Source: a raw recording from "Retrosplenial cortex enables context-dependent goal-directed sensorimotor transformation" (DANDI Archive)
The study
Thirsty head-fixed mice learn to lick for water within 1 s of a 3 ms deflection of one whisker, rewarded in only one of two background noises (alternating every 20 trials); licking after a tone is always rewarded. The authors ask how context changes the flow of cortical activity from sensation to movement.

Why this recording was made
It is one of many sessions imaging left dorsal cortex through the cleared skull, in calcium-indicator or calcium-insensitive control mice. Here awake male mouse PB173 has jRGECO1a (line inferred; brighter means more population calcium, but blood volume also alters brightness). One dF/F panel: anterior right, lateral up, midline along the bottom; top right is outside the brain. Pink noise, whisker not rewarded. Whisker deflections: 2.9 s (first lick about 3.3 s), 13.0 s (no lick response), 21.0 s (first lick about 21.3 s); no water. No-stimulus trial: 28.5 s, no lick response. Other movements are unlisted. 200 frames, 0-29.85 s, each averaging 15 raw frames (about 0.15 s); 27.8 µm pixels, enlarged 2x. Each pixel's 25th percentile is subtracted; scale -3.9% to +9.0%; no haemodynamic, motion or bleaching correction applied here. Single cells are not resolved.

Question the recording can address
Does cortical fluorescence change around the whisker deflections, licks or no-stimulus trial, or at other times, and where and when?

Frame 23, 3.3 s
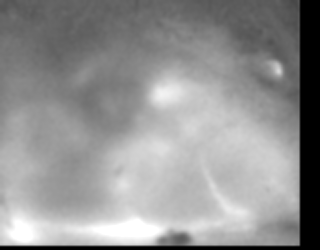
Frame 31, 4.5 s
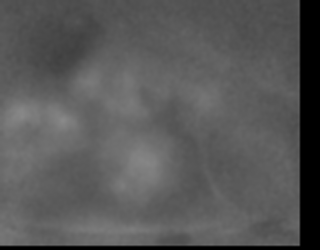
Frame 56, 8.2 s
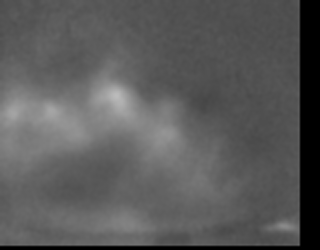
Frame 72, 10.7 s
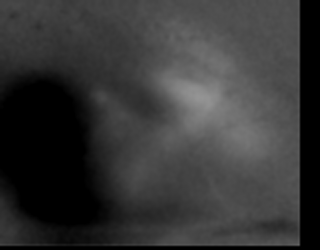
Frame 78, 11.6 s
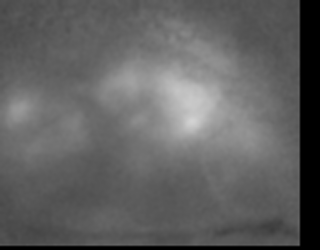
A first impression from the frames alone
Same broad-to-lateral-to-medial sequence after all three unrewarded deflections, including the one without a lick. Seen: broad brightening about 0.15-0.3 s after each deflection (3.2, 13.2, 21.1 s), then a lateral focus, then a medial patch reaching the display ceiling (3.6-3.9, 13.5-14.0, 21.6-21.9 s). The medial patch stays saturated at least as long in the trial without a lick. Inference: the deflection may trigger a stereotyped whisker, orofacial and body reaction that does not depend on the lick decision, so widespread cortical activation alone need not mean a lick was chosen. Vessel outlines and the midline change in the same frames, so motion inflates the first step; the later opposition between the patch and the fading midline argues for a neural part.

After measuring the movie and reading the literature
Brain's movement-like signal preceded the unlicked whisker tap
In one mouse, three whisker taps were each followed by brightening that ended in a bright patch, probably over limb cortex, but in the single trial without a lick that patch had lit up about 0.3 s before the tap, so this movie does not show a fixed reaction that ignores the choice to lick; the patch may mark body movement, which was not filmed here.

The claim that a whisker deflection triggers one stereotyped reaction whether or not the mouse licks lacks its decisive tests: body video and averages over many no-lick trials could not be obtained. What can be measured goes mostly against it.

Seen in 3 of 3 trials of mouse PB173: broad brightening by 0.15-0.25 s after the deflection, a lateral focus, then a medial patch that partly clips. In the one no-lick trial, however, the patch had already reached +3.7% contrast, touching the ceiling, at 12.75-12.90 s, before the 13.0 s deflection. It dipped, then rose again. In that trial the broad and patch rises after the deflection rank only at the 66th and 67th percentile of all times in the movie, against the 96th-99th in the two lick trials, partly because the baseline was raised. Longer clipping without a lick is therefore not a clean response.

Among 4 other no-lick deflections, 0 show all three steps. PB176 shows the broad step and the patch after its deflection, which favours an evoked reaction in some trials. PB186 shows no patch in 3 of 3. The patch follows 8 of 8 stimuli with a lick, one barely, and also appears with no stimulus. It was already on before 1 of 13 stimuli, this one.

The cause is inferred. I favour body movement, already under way before 13.0 s. Against this, the patch is rare between stimuli in this movie (2% of frames), so the coincidence is unusual. A mouth movement or undetected lick may explain the lateral focus, but PB186 has similar flashes without licks and no clear focus with them.

Could processing have produced this? Averaging 15 frames blurs 0.15 s and cannot place a response two frames before its cause; subtracting a fixed percentile from each pixel does not shift time. An event-time error cannot be excluded. Clipping hides true peaks. Excerpting leaves one no-lick trial from this mouse. Motion or blood contributes to the broad step; it is unlikely to make the patch, since the vessel edge is out of step and the tdTomato movie has none, but the midline correlates 0.67 with it and that control is one mouse without licks.

The nearest paper I opened is the source, whose PCA of lick and no-lick trials already suggests a late movement-driven activation across cortex. Stimulus-evoked uninstructed movement is also established (PMC9905016). What remains is a caution: in 1 of 5 no-lick deflections, strong activity was present before the stimulus, so a quiet window defined by licking may not mean a quiet cortex.

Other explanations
1. Deflection-evoked reaction independent of the lick decision (first reader), about 15%. For: usual lags after 13.0 s; PB176's no-lick trial has a broad step and a patch after the deflection. Against: the main patch starts before the deflection; full sequence in 0 of 4 other no-lick deflections; 3 of those 4 lack the patch. A reaction in some trials is not excluded. Order is not fixed either: in this mouse's other movie the patch reaches half-maximum before the lateral focus at 2.9 s.

2. Aborted or undetected lick at about 13.3 s, explaining the post-deflection part only; about 40% for that part. For: lateral focus near the given tongue/jaw S1 position, as strong as in this mouse's lick trials; the file lists a lick threshold. Against: the focus is not specific to licking: PB186 shows flashes of +2.2 and +2.9% after no-lick deflections, and both PB186 lick trials lack a clear focus (19th and 77th percentile); +2.0% occurs at 1.8 s in the main movie without a stimulus. Jaw trace not available.

3. Motion or blood only, about 8% for the patch, likely a contributor to the broad step. For: midline correlates 0.67 with patch. Against: vessel edge out of step; tdTomato has no patch. That control is one mouse, no licks and no confirmed movement.

4. Error in the 13.0 s event time, about 7%. The time comes from the caption and could not be checked independently. Against: a second step follows at the usual 0.2 s.

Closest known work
Nearest opened: PMC13313688 (source, passages). Same task and imaging; its PCA of lick and no-lick trials already proposes a late movement-driven cortex-wide component. Left as new here: only that one no-lick trial had a patch starting before the stimulus.
- PMC9905016 (opened, passages): sounds evoke stereotyped uninstructed body movements, some startle-like under 50 ms, that predict V1 activity. Differs in stimulus, area and method; no lick decision.
- PMC8285666 (opened, passages): whisker-to-lick widefield imaging; in trials without jaw movement, delay activity is localised to ALM. Differs in delay and in jaw focus.
- PMC10624423 (opened, passages): widefield whisker go/no-go task with forelimb and body movement tracked as a control. Differs in question.
- PMC8324299 (abstract only): widespread movement-related activity across dorsal cortex in a visual task.
- PMC8186564 (abstract only): widespread execution signals; confined cascade without overt movement.

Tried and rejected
- My first draft said PB176's no-lick trial lacked a broad step; a check shows +2.4% (95th percentile), now corrected.
- My first draft treated the lateral focus as a sign of a mouth movement; PB186 contradicts that (rival 2).
- Fixed lateral-to-medial order: holds at peak in the 3 main trials, not in this mouse's other movie.
- Comparing patch size or duration between lick and no-lick trials: not valid because of clipping and the early start.
- Image shift could not be measured without raw images. No haemodynamic correction was possible.
- Title searches for two recalled papers on movement and cortex-wide activity did not return them; not used.

